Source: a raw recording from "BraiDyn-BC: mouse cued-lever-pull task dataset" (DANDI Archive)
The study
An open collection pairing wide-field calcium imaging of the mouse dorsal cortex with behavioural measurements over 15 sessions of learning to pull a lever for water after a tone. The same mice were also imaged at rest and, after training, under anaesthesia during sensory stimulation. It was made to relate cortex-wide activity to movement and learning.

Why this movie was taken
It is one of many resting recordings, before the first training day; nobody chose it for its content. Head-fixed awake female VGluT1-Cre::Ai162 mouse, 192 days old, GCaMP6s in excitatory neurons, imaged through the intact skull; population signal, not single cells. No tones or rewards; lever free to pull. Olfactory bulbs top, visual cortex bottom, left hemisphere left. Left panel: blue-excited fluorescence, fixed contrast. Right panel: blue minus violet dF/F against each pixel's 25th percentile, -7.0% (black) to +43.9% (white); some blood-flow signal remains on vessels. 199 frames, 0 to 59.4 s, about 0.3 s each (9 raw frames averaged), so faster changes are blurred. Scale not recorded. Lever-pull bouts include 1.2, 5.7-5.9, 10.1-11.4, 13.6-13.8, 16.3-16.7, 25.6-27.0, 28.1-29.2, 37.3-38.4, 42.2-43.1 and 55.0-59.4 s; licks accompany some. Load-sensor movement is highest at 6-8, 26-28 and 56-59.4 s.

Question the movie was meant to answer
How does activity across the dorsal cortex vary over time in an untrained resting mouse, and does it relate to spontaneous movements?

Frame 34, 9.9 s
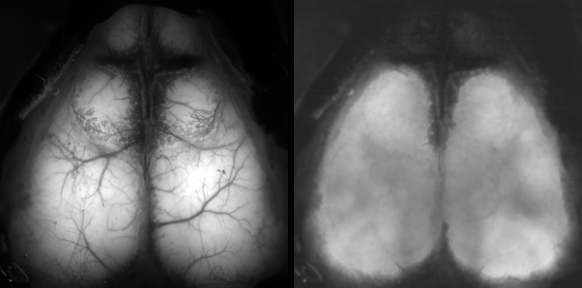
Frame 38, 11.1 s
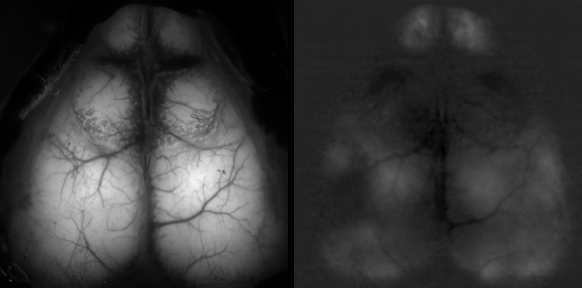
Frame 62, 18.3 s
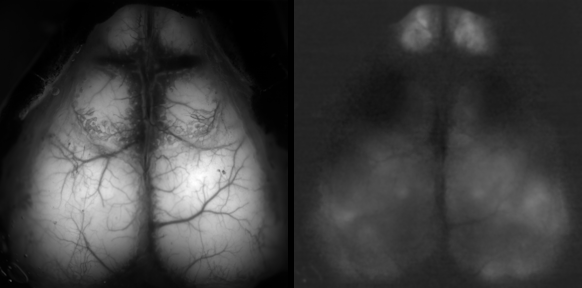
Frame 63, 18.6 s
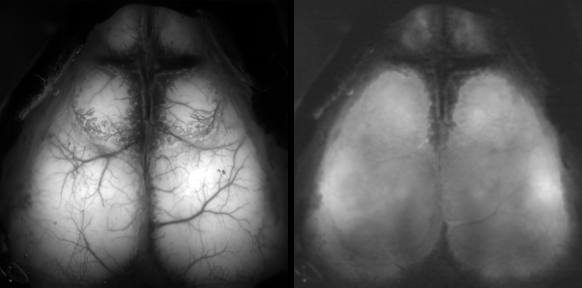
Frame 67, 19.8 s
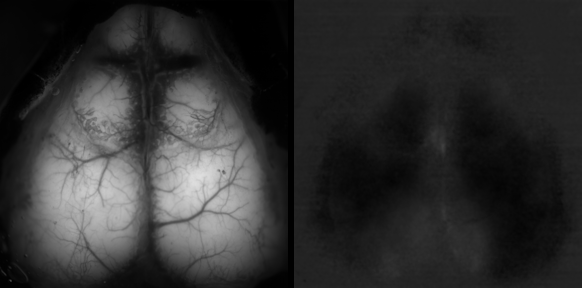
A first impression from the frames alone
Seven one-frame, cortex-wide surges in an untrained resting mouse, mostly at pull onset, each with a different regional weighting. Frames show most of both hemispheres rising together within one 0.3 s frame at 9.9, 18.6, 21.0, 31.5, 34.2, 40.5 and 54.9 s and mostly collapsing in about a second. The weighting is broad at 9.9, lateral sensory at 18.6, frontal at 31.5, frontal plus lateral sensory at 40.5 and visual at 54.9 s. Six fall within about 0.2 s of a recorded pull. Blue-excited fluorescence rises with the corrected signal, so subtraction did not create them. Established: interictal-like events occur in some GCaMP6 lines, but were rare or absent in tested VGluT1-Cre crosses and typically spare visual cortex [PMC5604087]. Inference: either brief arousal or motor drive, or hypersynchronous discharges that jerk the limb. The moving focus and visual participation fit neither standard account neatly.

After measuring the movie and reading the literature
Brief cortex-wide surges mark one mouse
In one minute of rest, one mouse's cortical surface flashed nine times with large half-second bursts, seven of them as the lever moved; they resemble seizure-like spikes known from other calcium-sensor mice, but without electrical recordings a normal startle or twitch is nearly as likely.

What is untested comes first: no electrical, muscle, pupil or 30 Hz data were available, so the cause of these surges is inferred.

In an awake resting mouse, cortical activity usually rises and falls over one to several seconds, larger when the animal moves. Mouse #127 also shows something sharper. Within one 0.3 s frame the mean of both hemispheres jumps by about 11-26 points of dF/F, then mostly collapses within a second. All seven listed events are there, and two at 1.2 and 3.9 s belong with them: nine in a minute. Blue-excited light carries the change; violet light, off-brain pixels, image shift and the olfactory bulbs do not. Averaging cannot have created the surges, though it may make staggered onsets look simultaneous.

Their geography is less varied than claimed. Five of nine share one fronto-lateral map, others are broad, and one is led by visual cortex. Seven of nine fall within 0.2 s of a pull (p 0.0014), yet nine of sixteen pull bouts have no event. Load-sensor movement tracks mean activity (rho 0.74) but not jump size (rho -0.23), so ordinary motor drive fits poorly.

Two task excerpts from the same mouse, seven and ten days later, contain eight and two such events; three other mice have none or one each. Rate, symmetry and common fronto-lateral weighting match epileptiform events published in other GCaMP6 lines (PMC5604087), where visual cortex takes part occasionally. Ai162 mice are not in the tables I read there. The source paper says its animals showed no aberrant short, large activity, citing a supplementary figure I could not see. These traces sit awkwardly with that, but its criterion may differ.

Several results count against a pathological reading. Divided by each movie's own variability, the surges (2.0-5.0) overlap single peaks in mice 116 (4.3) and 130 (4.6), so mouse 127 may partly have higher gain. This movie has no clean amplitude gap. Day-5 events are not tied to pulls (3 of 8). Mouse 130 gave one equally large surge to a tone, and mouse 116 has narrow peaks of up to 29 points in visual cortex. Mouse 105's small narrow peaks could be the bottom of one continuum.

I put interictal-like discharge at about 50% and strong but normal startle or arousal twitching at about 43%. The claim covers one mouse, in 3 of 3 one-minute excerpts. The raw frames, body video and full sessions would decide: narrow discharge followed by movement within tens of milliseconds favours the first; whisking and pupil changes scaling with amplitude favour the second.

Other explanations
1. About 43%: normal brief arousal, startle or twitch events, strong in this mouse.
For: 7 of 9 coincide with pull onsets; mouse 130 shows one 29.9-point surge at a tone followed by a pull; spontaneous whisker and body twitches with pupil dilation are established (PMC13326863); mouse 105 has many small narrow cortex-wide peaks up to 10 points, perhaps the low end of one continuum; the squared event maps lie 95% or more within five components of ordinary activity, though this is mostly the shared mean. Two day-5 events follow a tone by 0.4-0.5 s.
Against: jump size is unrelated to load-sensor movement; the next two tones in mouse 130 gave slow rises. Pupil and whisking were not available to test this directly.

2. About 5%: motor command or movement feedback of the pull. Against: 9 of 16 pulls lack an event, 2 of 9 events lack a pull, and maps are not consistently forelimb. At 31.4 and 40.4 s the pull precedes the frame of the large rise, which favours feedback, but 0.3 s bins cannot order them.

3. About 2%: illumination, motion, subtraction or display artefact. The violet, off-brain, bulb and shift measurements argue against it, as do differing regional maps.

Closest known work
Nearest, opened in parts: PMC5604087 (Steinmetz 2017). Same: large (>10% dF/F), brief, bilateral, 0.1-0.5 Hz events in widefield calcium, forming a prominence-width cluster, mostly antero-lateral, occasionally visual. Different: mostly Emx1-Cre;Ai93; Slc17a7-Cre;Camk2a-tTA;Ai93 1/5, Slc17a7-Cre;Ai95 0/7, Ai162 not in the tables read; 'no obvious behavioral manifestations', whereas 7 of 9 here coincide with lever movement. Left as new: a candidate case in one VGluT1-Cre::Ai162 mouse, in a dataset described as free of them.

PMC13326863 (opened in parts): spontaneous whole-body twitches with whisking and arousal; auditory cortex by two-photon, not cortex-wide surges.

PMC11136495 (opened in parts): pan-cortical two-photon imaging aligned to 'twitch' and other behaviours, including CaMKII-Cre x Ai162 mice; my word search found no epileptiform remark.

PMC9671502 (opened in parts): seconds-long cortical signals before lever pulls and paw movements, not half-second surges.

PMC5550430 (abstract only): drug-induced focal interictal events in V1 with homotopic spread.

Daigle 2018 (PMC6086366), which the authors cite on this point, could not be opened; Ai162 events may already be described there.

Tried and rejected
- Violet subtraction, motion, off-brain light, saturation as cause: not supported.
- 'Exactly seven events': nine by my criterion, 7-10 depending on threshold.
- 'Each with a different weighting': five fronto-lateral maps correlate 0.86-0.95.
- Clean amplitude gap in this movie: not shown; clear only on day 5.
- Absolute-amplitude separation from other mice: weaker after dividing by MAD.
- Local precursor at the same focus: present at 3.9 and 40.5 s (r 0.91, 0.94), absent in the others.
- Coupling to tones, licks or pulls on day 5: not significant. On day 8 the three jumps chosen fall within 0.3 s of licks (p 0.008), too few to weigh, and one is a broad event.
- Narrow visual-cortex peaks as a marker: rejected, since mouse 116 has them up to 29 points.
- Averaging: nine raw frames per frame cannot create a surge, but can make staggered onsets look simultaneous, hides width below about 0.5 s, and prevents ordering of surge and pull. The per-pixel 25th-percentile baseline does not create jumps (raw blue shows them). Excerpting: one minute per session, so rates and the absence in other mice may not hold for full sessions.

